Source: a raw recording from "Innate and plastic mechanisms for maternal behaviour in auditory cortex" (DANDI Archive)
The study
Pup mice away from the nest emit ultrasonic distress calls, and virgin females can learn to retrieve them while co-housed with a mother and litter. The authors imaged calcium in excitatory or inhibitory neurons of female auditory cortex during tones, pup calls and calls morphed in tempo, to ask how much call sensitivity is innate and how experience and oxytocin shape it.

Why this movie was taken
It is one of many recordings made across animals and co-housing stages. This one is the baseline of a pup-naive virgin female (C57BL/6), before co-housing. Pup calls with changed inter-syllable intervals were played; sound times are not stored. The session label includes 'j1a', listed as a non-prototypical call, and several numbers that are not explained. In vivo two-photon imaging, excitatory neurons; the calcium indicator is not named, and a cell brightens as calcium rises with firing. One grey panel, 3.9 frames per second, 232 frames, 0 to 59.14 s, an excerpt (raw frames 757-990 of 2020). Running mean of 3 frames (0.8 s) and light smoothing blur fast events; contrast is fixed; motion and bleaching are uncorrected. Scale not recorded; orientation may be rotated or mirrored. The clip was not chosen for its content and may be uneventful.

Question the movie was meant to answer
Do excitatory cells in a pup-naive female's auditory cortex change brightness while tempo-morphed calls are played, and if so which cells, when and how strongly?

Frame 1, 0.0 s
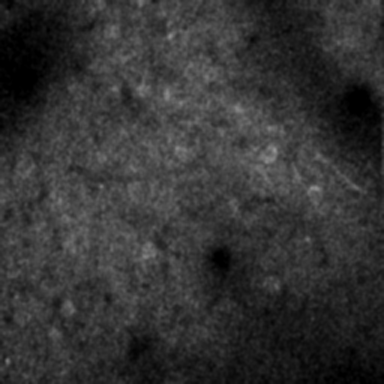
This is auditory cortex of an awake or lightly handled state we cannot verify, in a female who has never cared for pups, viewed through its excitatory neurons. These cells receive sound-driven input from the thalamus and from one another. When one fires, calcium enters through voltage-gated channels, binds the indicator and brightens the soma, then is cleared over roughly a second or more. Inhibition normally keeps such firing sparse. The experiment asks whether this naive circuit already responds to pup calls, and whether changing the gaps between syllables alters which cells respond.

At the start most of the population looks quiet. A few somata stand out only modestly from a diffuse haze of labelled dendrites and axons, the neuropil. Two of them, near the large dark band, appear as rings, as expected when indicator fills the cytoplasm but is kept out of the nucleus. A thin process beside them is probably a dendrite or axon in the plane. The dark bands and round gaps are probably blood vessels, which carry no indicator and shade tissue beneath them.

One frame cannot separate recent firing from high indicator expression, so these brighter cells serve as a baseline. Sound times are not stored, so any later rise cannot be tied to a particular call.

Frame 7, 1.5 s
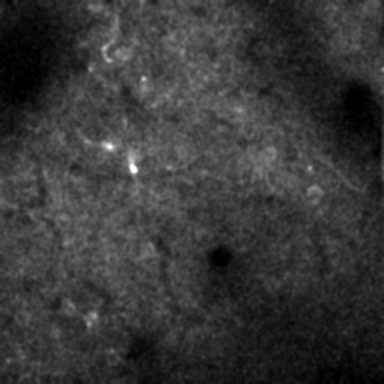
A few excitatory neurons probably fire almost together here, and calcium fills their cell bodies and nearby branches. From about 0.5 s two compact bright structures with thin processes brighten in the same second, one of them near the centre (the compact structure) and one just above it. A soma in the lower left follows from about 1.0 s, and a hooked process beside a rounded soma from about 1.3 s. Each takes roughly a second to climb, which is what calcium entry during a short burst of spikes would give once blurred by the averaging.

Movement of the brain through the focal plane could also reveal new structures, but it should redraw the capillaries and swap the resting somata as well. The thin dark channels, including the one running beneath the compact structure, keep their course, and the two ring-shaped cells by the dark band stay in place at similar brightness. A small wobble could still help a very thin process to appear.

The hooked process may be a dendrite or axon of an active cell whose soma lies out of the plane. Only a handful of cells join, so the event looks sparse, and no known sound marks it.

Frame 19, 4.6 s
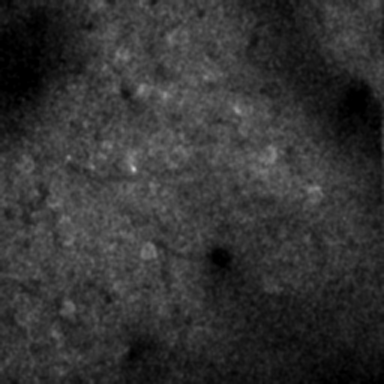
The cells that fired together now clear their calcium, and the cortex falls back toward quiet. The hooked process peaks near 2.0 s and is gone by about 3.6 s. The lower-left soma peaks at the same moment, and the rounded soma beside the hook at about 2.6 s. The compact structure and the one above it peak near 1.8 s and sink more slowly, to less than half by 4.6 s. A thin process fading before thick structures fits its larger surface for its volume, which lets a dendrite or axon pump calcium out faster than a soma, although different spike counts would also spread the decays.

The fading happens in place. The capillary beneath the compact structure and the one beside the round vessel shadow keep their course, and the resting rings near the dark band persist. A return from a different depth is therefore a poor explanation.

The soma to the left of the round vessel rises only slightly near 3.1 s and settles again. No new group of cells joins, so the first volley looks like a single brief event followed by recovery.

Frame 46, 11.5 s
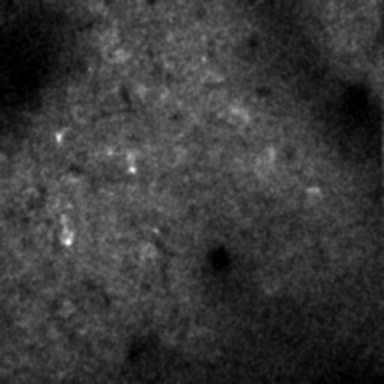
After about five quiet seconds, single excitatory cells begin to fire again, one after another. The compact structure stays faint until about 9 s, climbs within a second to a peak near 10.0 s, and is down by about half at 11.5 s. The capillary beneath it and the ring-shaped cells near the dark band do not change with it, so a local calcium rise is the best reading. It brightened in the same place in the first seconds, which makes it a cell, or part of one, that has fired twice.

As it declines, a compact spot toward the upper-left vessel shadow rises from about 10 s to a peak near 11.5 s, and an elongated soma farther left switches on at about 11.3 s with a process attached. The process brightens with the soma, so calcium probably enters both, as when spikes spread back into a dendrite.

Most other cells show no rise. Excitatory cells in auditory cortex usually fire sparsely because inhibition closes in quickly after each volley, and these staggered single-cell events look like that regime.

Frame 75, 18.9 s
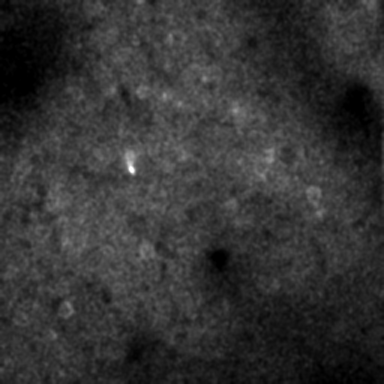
The farther-left cell probably fires two bursts, then the compact structure takes over. The farther-left soma is teardrop-shaped with a tapering process, as expected of a pyramidal cell and its dendrite. It is brightest near 12.0 s, sags by about 13.3 s, peaks again near 14.3 s, and then loses half its signal in about a second. A second peak before the first has cleared means new calcium entered, so this is not one long decay.

As it fades, the compact structure rises from about 15.1 s to a peak near 16.4 s and stays bright to 18.9 s. The dark channel beneath it, probably a capillary, keeps its course throughout, so the rise is best explained by calcium. Holding its brightness for more than two seconds suggests continued firing and not a single burst. The spot toward the upper-left vessel shadow flashes again at about 15.9 s, and the soma just left of the round vessel brightens weakly from 16 to 18 s.

The cells thus take turns, with only two or three active at any moment. Resting rings near the dark band stay unchanged, and nothing links the sequence to a call.

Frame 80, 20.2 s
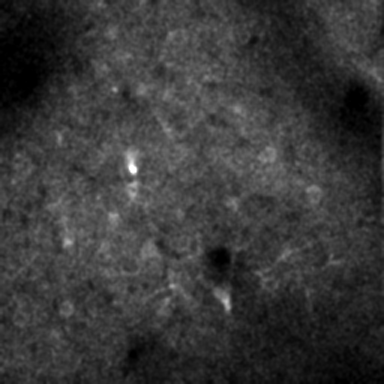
Several excitatory cells and their branches now switch on within a second, so a small group is probably firing together. A tapering cell body beneath the round vessel and a soma just below the compact structure brighten from about 19.5 to 19.7 s. Branching neurites on both sides of the vessel light up with them, and by 20.0 s the soma below and left of the compact structure and the farther-left soma begin to rise.

The neurites probably belong to active cells, some with somata outside the plane, because spikes that spread back from a soma open calcium channels along its dendrites. Their branches cross in front of the thin dark channel beside the vessel, partly masking it, but its course is the same before and after. Resting somata, including the rings near the dark band, do not change. A jump in depth would have swapped these too.

The compact structure, already bright since about 16.4 s, gains only a little. A shared drive, such as a sound, a change in arousal or activity passed between connected cells, could recruit the group. The movie cannot tell these apart.

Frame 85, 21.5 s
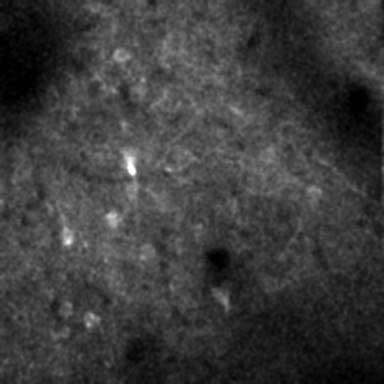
The shared activity spreads in a short sequence from cell to cell. The tapering cell beneath the vessel peaks near 20.5 s, and the branching neurites around the vessel are already fading. The soma below and left of the compact structure peaks near 21.0 s, the farther-left soma with its process near 21.2 s, and the lower-left soma starts from about 20.7 s and is still climbing at 21.5 s. Each stays in place as it brightens.

Staggered peaks over about a second are what recurrent excitation would produce, as one set of cells drives the next and inhibition shuts the earlier ones down. They could equally come from cells that respond with different delays to one outside drive. The averaging blurs differences much shorter than this, so the order of close neighbours is uncertain.

A fine process along the large dark band and somata near the upper-left vessel shadow also brighten. Because the capillaries and resting rings hold still, the gains and losses look like calcium entering some neurons while others clear it. The cells that dim are those that fired first.

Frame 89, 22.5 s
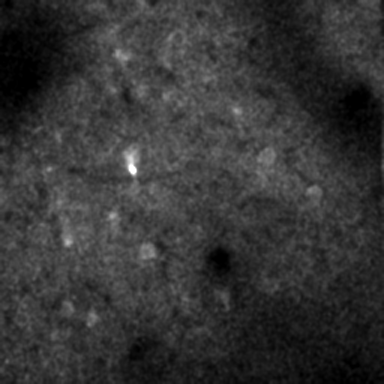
The last cells of the shared event fire, and the earlier ones clear their calcium. At 21.8 s a thin process runs down from the compact structure with a side branch nearby, so that structure is probably part of a neuron whose dendrite has just filled with calcium. These branches and the looping neurites beside them are nearly gone by 22.5 s, well before the compact structure dims. Thin branches clear calcium quickly, which may be why they mark the moment of firing better than thick parts.

The farther of the two somata left of the round vessel, steady until now, brightens from about 21.5 s to a modest peak near 22.3 s, and so joins late. The somata below and left of the compact structure, farther left, and beneath the vessel all lose brightness without moving.

The compact structure stays very bright. Its signal rose sharply near 15 s from a faint start, so strong labelling alone cannot explain it. Repeated firing that outpaces clearance is more likely.

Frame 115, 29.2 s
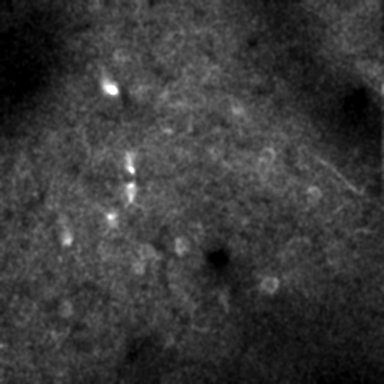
Neighbouring excitatory cells fire in turn, with the busiest moments at about 27 s and 29 s. Activity first ebbs, and the compact structure falls to about half its brightness by 25.9 s, the farther-left soma lower still. A soma tucked below the cell left of the round vessel then switches on near 26.4 s and fires again near 28.4 s. The soma nearest the vessel flares with a trailing process to a peak at 27.1 s and loses half its signal in about 1.3 s. Between them, a third soma with its own resting outline hardly changes, so focus cannot explain either flare. The compact structure and the farther-left soma recover near 27.5 s.

A second group starts at about 28.2 s. The soma near the upper-left vessel shadow becomes one of the brightest cells in view by 29.2 s, along with the soma just below the compact structure, the one below and left of it and the ring-shaped cell below and right of the vessel. Four cells starting together suggests a common drive.

The cell beyond the dark band also brightens near 26.4 s. The cells that join differ from one second to the next, so this is not one fixed group.

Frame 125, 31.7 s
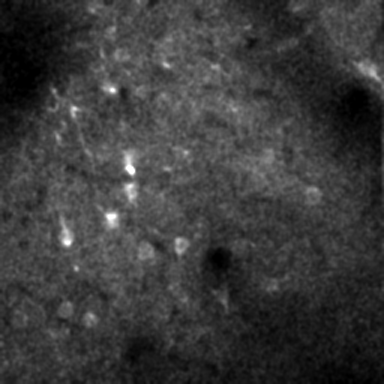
Many excitatory cells and branches fire together at about 31.5 s, the broadest event so far. The soma just left of the round vessel leads with a second burst, rising from 30.0 s to a peak near 30.7 s. From about 30.5 s the soma below the compact structure, the one below and left of it, the farther-left soma with its process and the cell beyond the dark band all climb to peaks around 31.5 to 31.7 s. Branching neurites and a long thin process near the upper-left vessel shadow light up with them. Roughly a fifth of the places that are active at any time in this tissue rise within one second.

A shared drive is the simplest explanation, whether sound, arousal or activity spreading through local connections. The resting somata near the dark band and the course of the capillaries do not change, which argues against a shift in depth.

The bright soma near the upper-left shadow fades steadily through this period, down by about half from its 29.4 s peak, as expected when a cell that fired earlier clears its calcium while others are recruited.

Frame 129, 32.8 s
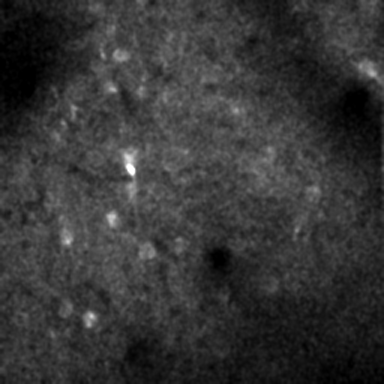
The broad event ends, with a late recruit and then recovery. The lower-left soma rises from about 31.2 s to a peak near 32.3 s, about half a second after the main group, while the small ring-shaped cell beside it barely changes. The compact structure peaks at the same time, and its thin descending process and a curved neurite beside it are visible until about 32.5 s. Both are nearly gone by 32.8 s, so the branches clear before the thicker part does.

Many of the same places brightened near 21 s, including this process, the curved neurite and the ring-shaped cell near the upper-left vessel shadow, which fires again now. The repetition suggests an ensemble of connected or similarly driven cells that is recruited as a unit. It also explains why the tissue looks so alike on the two occasions without any need for the focal plane to revisit a depth.

The soma just left of the round vessel, the farther-left soma and the neurites near the upper-left shadow all dim in place. The interval of about ten seconds between the two events is noted, but two events cannot establish a rhythm.

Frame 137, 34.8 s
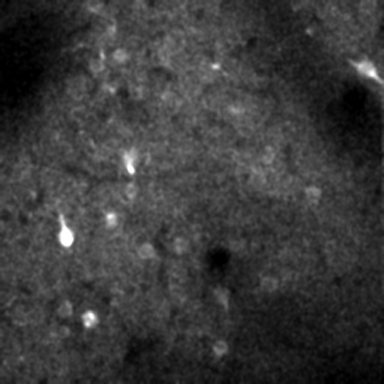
The farther-left cell fires a strong burst here, and several other cells fire around it. Its soma is dim but in place at 33.5 s, climbs steeply through 34.1 s and is among the brightest cells by 34.8 s. The tapering process lights up with it, as expected of a pyramidal cell whose spikes spread back into the dendrite. In awake mouse cortex, calcium signals in soma and dendritic trunk are in fact strongly coupled (PMC6974354). The soma to its upper right changes much less meanwhile.

The tapering cell beneath the round vessel peaks first, near 33.8 s, as it did early in the event near 20 s. The cell beyond the dark band peaks near 34.3 s. The lower-left soma then rises again from 33.8 s, and a ring-shaped cell farther below the vessel emerges from 34.1 s. The four cells therefore follow one another within about a second and a half.

The long neurite along the large dark band flashes near 33.5 to 33.8 s and goes, as a thin branch with quick clearance would. Capillaries and resting somata hold their pattern, so the sequence is best read as firing. No call time is known.

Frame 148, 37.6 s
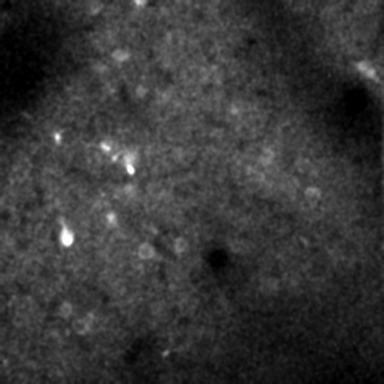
The soma just left of the round vessel fires again, its third strong burst, and the farther-left cell keeps going. The near-vessel soma goes from a faint ring at 34.8 s to bright by 35.3 s, peaks near 36.4 s and is a dim ring again by 37.6 s, while its neighbour changes little. Its trailing process brightens along with it, as a calcium-filled dendrite would.

The farther-left soma stays at or near the top of the display range from 34.8 s until about 37 s. A single burst would have halved in one to two seconds, so it probably keeps firing. Its true strength is hidden once it saturates. The lower-left soma, in contrast, peaks at 35.1 s and falls to a faint ring in place by 37.6 s, which is what clearance without further firing looks like.

The cell just above the compact structure, with its branching process, switches on from about 35.6 s and peaks near 36.4 s. Then separate spots nearby and toward the upper-left shadow brighten near 37.6 s, probably cut segments of active neurites. Cells here take turns over about two seconds, so activity is less synchronous than in the broad event before it.

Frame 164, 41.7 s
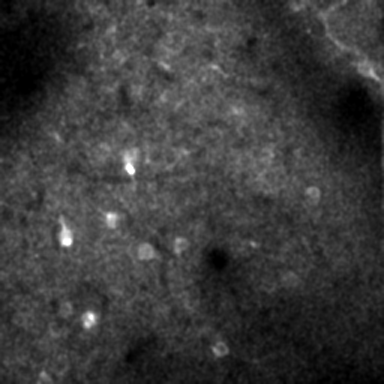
Three excitatory cells fire in quick succession near 40 s, and a broader event starts at the end. The lower-left soma goes from a faint ring at 38.9 s to very bright by 39.7 s, while the small ring-shaped cell beside it barely changes. Of the two somata left of the round vessel, the farther one rises from 39.4 s to a peak between 40.2 and 40.5 s, its strongest so far, and the nearer peaks just after, near 40.7 s. Both lose about half their signal in the next second. Their order is close to the averaging time, so the lag between those two is uncertain. Shared input, from sound or from connected cells, could recruit all three.

The farther-left soma declines slowly and then rebounds with its process from about 41.2 s. At 41.5 to 41.7 s a ring-shaped cell far below the vessel and a long branching neurite beyond the dark band appear, and the lower-left soma begins to climb again before its last burst has cleared.

These distant cells and branches start together, while the capillaries and resting somata hold their pattern. A new shared volley is therefore likelier than a change of depth.

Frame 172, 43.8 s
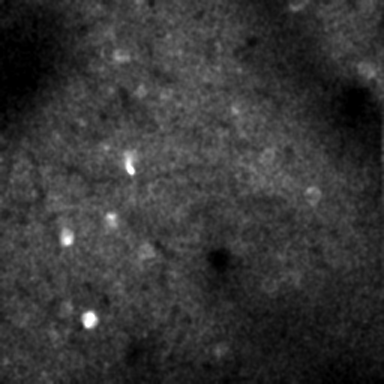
A large part of the visible ensemble fires together near 42 s, equal to the widest event so far. Within about a second the farther-left soma with its process, the lower-left soma, the ring-shaped cell far below the vessel, the soma below and left of the compact structure, the thin process of the compact structure and many scattered neurites all brighten, nearly a quarter of the places that are active at any time. The lower-left soma saturates the display from about 42.5 to 43.8 s, so it is still firing or very heavily loaded. The others decline at the pace of calcium clearance.

Many of the same places took part near 21 and 31.6 s. Events in which the same cells recur at intervals of about 10.3 s look like one ensemble driven on a cycle. A trial-locked sound could do this, and so could a slow swing in arousal or network excitability. Vessel-diameter oscillations near 0.1 Hz are also known in cortex (PMC12285523), but the capillaries keep their course and the resting somata their brightness, so tissue movement is a poor cause.

Without sound times the cycle cannot be assigned to the calls.

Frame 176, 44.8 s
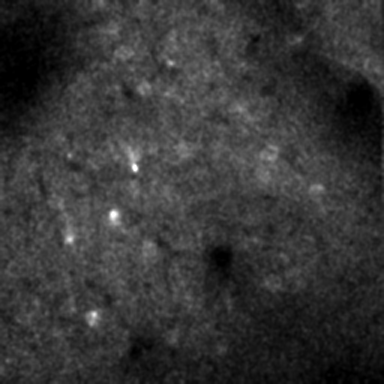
The brain itself moves here, the first clear displacement of the clip, while one excitatory cell fires. Between about 43.8 and 44.8 s all the cells and the vessel shadow slide together by roughly a third of a cell-body width. The depth changes as well. A dark channel, probably a capillary, extends to the round vessel, the compact structure narrows, the farther-left soma shrinks to a spot, and the ring near the dark band becomes a cap. A shared slide along with redrawn capillaries is what a shift of the brain against the skull or window would give, for example if the mouse moved or tensed.

The soma below and left of the compact structure nevertheless brightens, from about 43.3 to 44.5 s. Its neighbours dim at the same time, which fits firing, but it too has changed depth and the gain could be partly optical.

The lower-left soma dims from 44.0 s while its small ring-shaped neighbour persists, so clearance of its last burst is probably part of the fall. From this point, brightness can be compared with earlier values only with care, because some cells may have left the plane.

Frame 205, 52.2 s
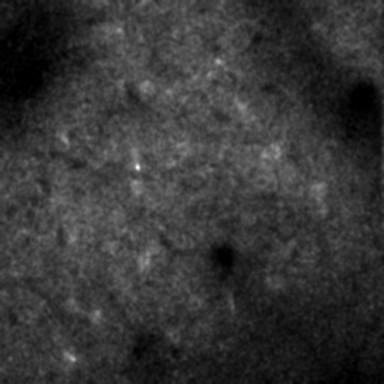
Cells that are in view at the new depth fire after a quiet spell, and one flares strongly near 50.9 s. The soma below and left of the compact structure loses its signal in place by 47.4 s, as do the farther-left and lower-left somata, and the compact structure dims with them. The fading of the last group mixes calcium clearance with the displacement that began near 44 s, which the tissue has not reversed.

From about 48.6 s the lower-left soma brightens in two steps, near 49.4 and 50.7 s, while the small ring beside it stays faint. A structure with a thin process near the bottom left is also active from 48.1 s until about 52 s.

The strongest flare comes from the soma tucked below the pair left of the round vessel, the same cell that fired near 26 and 28 s. It is a faint patch at 49.7 s, peaks at 50.9 s and is weak again by 52.2 s, while the farther cell of the pair, right beside it, stays dim. That contrast between touching neighbours makes calcium entry likely. The compact structure and its descending process partly recover at the same time.

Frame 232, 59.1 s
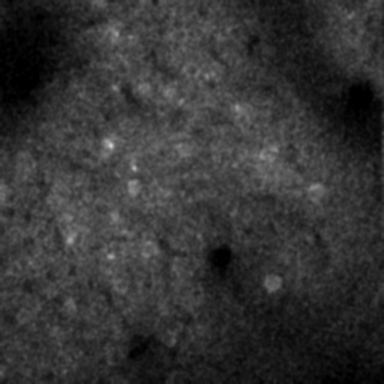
Two small groups of excitatory cells fire in this last stretch. In the first, near 53 s, the cell above the compact structure brightens with its process to a peak at 53.8 s, the compact structure rises alongside it, and branching neurites at the left edge flash beside a soma just entering the view. The cell above then stays bright until about 58 s, so it probably keeps firing.

In the second, the soma just below the compact structure rises from 55.3 s, and the soma below and left of it and the farther-left soma with its process follow within half a second. All three peak near 56.6 s. The ring-shaped cell below and right of the round vessel starts later, near 56.3 s, and peaks at 57.1 s. A thin process running from the below-left soma toward the vessel lights up with it. All four lose about half their signal in roughly a second but keep their places, while the ring near the dark band barely changes.

The ring below the vessel fills to a disc by 59.1 s, probably because the plane creeps off its nucleus. Sound, arousal or spontaneous network activity could recruit such groups, and without sound times call or tempo sensitivity remains untested.

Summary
Excitatory neurons in auditory cortex receive thalamic and local input; spikes admit calcium, which brightens the indicator and then clears in a second or two. In this pup-naive female, activity is sparse most of the time, with single cells or small groups firing in turn, but it is gathered at times into wider events. Until about 43.8 s the capillaries and resting somata keep the same pattern, so the many cells and branches that appear and fade are best read as firing, with only minor wobble. Then, between about 43.8 and 44.8 s, the brain slides by about a third of a cell-body width and changes depth, and it mostly stays displaced to the end.

The clearest single-cell bursts are the farther-left soma, probably pyramidal (12.0, 14.3 and 33.5 to 34.8 s), the soma nearest the round vessel (27.1, 30.7, 36.4 and 40.7 s), the lower-left soma (35.1, 39.9 and 42.5 to 43.8 s) and a soma tucked below the pair beside the vessel (26.4, 28.4 and 50.9 s). The widest events fall near 31.5 and 42.0 s, when about a fifth to a quarter of the active places start within one second. A smaller one near 21 s recruits many of the same places. Four cells fire within about two seconds near 56.6 s.

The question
Partly. Some excitatory cells of this naive female clearly change brightness during the session, probably through firing, and several go from faint to among the brightest cells in view. The best evidence is somata that rise within a second, fall by half in one to two seconds and keep their place beside steady neighbours. Display saturation hides the true peak of the strongest cells, and values before and after the 44 s displacement are not comparable. Without sound times, the movie does not show whether any rise followed a call, or whether inter-syllable interval mattered. The roughly 10 s spacing of the wide events could be a trial interval, but that is a guess. It neither supports nor rules out innate call sensitivity. In other work, neurons of naive mice tagged by ultrasonic calls responded to them only slightly more than untagged ones, whereas those of mothers responded strongly (PMC5830453).

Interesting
1. One ensemble seems to return about every 10.3 s, near 21, 31.6 and 42 s, with many of the same cells and branches. It may be locked to repeated sounds, or to a slow swing in arousal or network excitability. I am fairly confident that the same cells recur, less so of the rhythm, since three events are few and another baseline recording from this mouse showed no such spacing. Aligning the full recording to sound times and silent trials, with pupil and running recorded, would separate the explanations.

2. The lower-left soma fires repeatedly and often late, peaking about half a second after the main group near 21.5 and 32 s. It may be driven by the cells that fire first. I have moderate confidence in its bursts and low confidence in the order, because the averaging blurs short delays. Faster imaging, with stimulation of single leading cells, would test whether they recruit it.

3. Thin branches of active neurons, such as the hooked process at 2 s, the neurites around the vessel at 20 s and those at the left edge at 53 s, light up and clear sooner than thick parts. They probably belong to cells whose somata lie outside the plane, so the plane understates how many neurons join each event. I am moderately confident. Volumetric imaging with a calcium-insensitive second label would trace them to their somata and rule out residual focus changes.

